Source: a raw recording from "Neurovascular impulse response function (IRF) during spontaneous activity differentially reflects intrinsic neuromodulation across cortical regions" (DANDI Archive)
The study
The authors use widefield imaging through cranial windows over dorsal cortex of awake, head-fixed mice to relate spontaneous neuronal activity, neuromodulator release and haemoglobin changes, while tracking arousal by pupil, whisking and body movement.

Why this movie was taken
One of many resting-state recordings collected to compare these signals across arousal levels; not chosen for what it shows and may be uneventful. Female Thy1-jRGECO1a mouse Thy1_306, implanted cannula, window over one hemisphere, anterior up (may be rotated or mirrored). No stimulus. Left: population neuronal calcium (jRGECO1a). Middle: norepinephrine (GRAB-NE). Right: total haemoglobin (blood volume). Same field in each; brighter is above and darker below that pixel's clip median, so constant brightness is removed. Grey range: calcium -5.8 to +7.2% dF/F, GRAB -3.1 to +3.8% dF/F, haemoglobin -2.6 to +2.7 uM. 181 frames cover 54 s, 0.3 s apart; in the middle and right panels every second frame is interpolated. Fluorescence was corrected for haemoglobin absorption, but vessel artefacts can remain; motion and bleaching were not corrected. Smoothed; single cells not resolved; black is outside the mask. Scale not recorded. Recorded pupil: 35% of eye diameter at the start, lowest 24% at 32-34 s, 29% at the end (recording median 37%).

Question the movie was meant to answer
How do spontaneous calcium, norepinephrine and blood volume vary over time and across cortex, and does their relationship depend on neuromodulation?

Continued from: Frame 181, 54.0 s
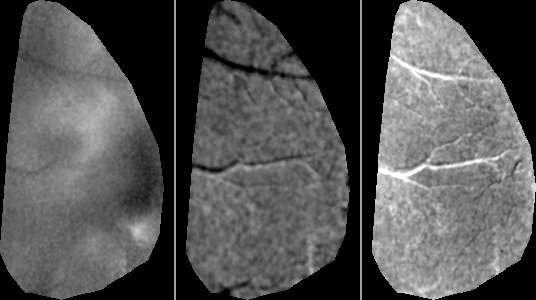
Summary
Pyramidal neurons recruit one another into regional bursts, then probably lose excitability or input. Their activity can dilate arterioles, while arousal-linked norepinephrine may constrict them.

The mouse began moderately aroused, with norepinephrine signal high and blood volume low (0.0 s). Early bursts were patchy; by 9-11 s lateral neurons alternated about once per second. As the pupil constricted toward 24% (32-34 s), lateral cortex began falling far below its median, from 15.9 s and repeatedly afterward (21.0, 28.5, 37.8, 40.8, 52.8 s), often rebounding within 0.3 s. A brief arousal at 34-36 s reopened the pupil to 29% without ending this pattern. The most widespread burst came at 44.7 s, followed by posterior suppression, and a second broad one at 47.7 s. Activity weakened around 48.6-51.0 s, then strong switching resumed. These phases resemble drowsy down states, although calcium alone cannot prove them.

Blood volume combined hemisphere-wide swings with regional changes that followed calcium by about 1 s. Norepinephrine signal fell by nearly 3% to its lowest at 24.0 s, while the pupil was still constricting, partly recovered by 30 s, then fluctuated around its median.

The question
The movie answers partly. Calcium varied fastest and most regionally: changes shared by the whole hemisphere made up about 39% of its variance, against 76% for blood volume and 87% for norepinephrine signal. With the shared part removed, blood volume in each region followed its calcium, best at 0.9 s (correlation 0.43; chance stayed near 0.1), and other clips, one of the same mouse when more aroused and one of another mouse, showed a similar lag. The match was weakest at 2-8 s and around the pupil minimum (28-35 s). Coupling was as strong when the norepinephrine signal was high as when it was low, so this clip shows no dependence on it, though its range was small and nothing was manipulated.

Global blood volume showed no strong relation to norepinephrine signal. High norepinephrine with low blood at 0.0 s, and blood falls after signal rises at 34.8-36.6 and 49.8-50.4 s, fit constriction; 1.2 and 40.8 s show the two high or rising together. A mutant sensor blind to norepinephrine, in another mouse, had equally large fast fluctuations, so single pulses here cannot be read as release. The slow early decline exceeds that control and fits falling arousal, with bleaching possibly adding. GRAB-NE also rose slightly with local calcium at no delay, which could be optical cross-talk, imperfect correction or local release.

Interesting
1. Regional groups. The anterior pole and lateral margin tended to fire together (correlation 0.45), central-medial and central neurons formed another group (0.81), and anterior and central-medial groups were nearly independent, though sometimes one fired while the other was low (23.1, 26.4 s). Lateral silence beside active medial or anterior neurons could mean local sleep-like states within shared networks. Fairly sure of the pattern, unsure of the mechanism. Test: laminar recordings of spikes and field potentials during imaging, with EEG staging.

2. Two neighbouring posterolateral foci. One burst at about 10.8, 20.1, 22.5 and 36.6 s; another, nearer the edge, at 4.8, 33.9, 37.5, 40.2 and 49.5 s. They could be sensory areas or network hubs, or locally hyperexcitable sites. Fairly sure they recur separately; function unknown. Test: sensory mapping, local recording and silencing.

3. Global blood swings every 2-4 s early on, and deeper troughs at 36.6, 42.0 and 50.4-52.8 s during or soon after recorded movement. Shared drive may move blood volume; in other work the global component follows arousal (PMC4922613). Breathing is too fast to resolve at this sampling and could be aliased. Low confidence that the fast swings are vascular. Test: faster, motion-corrected imaging with respiration, heartbeat and arteriole-diameter measurements, plus the mutant sensor in the same mice.

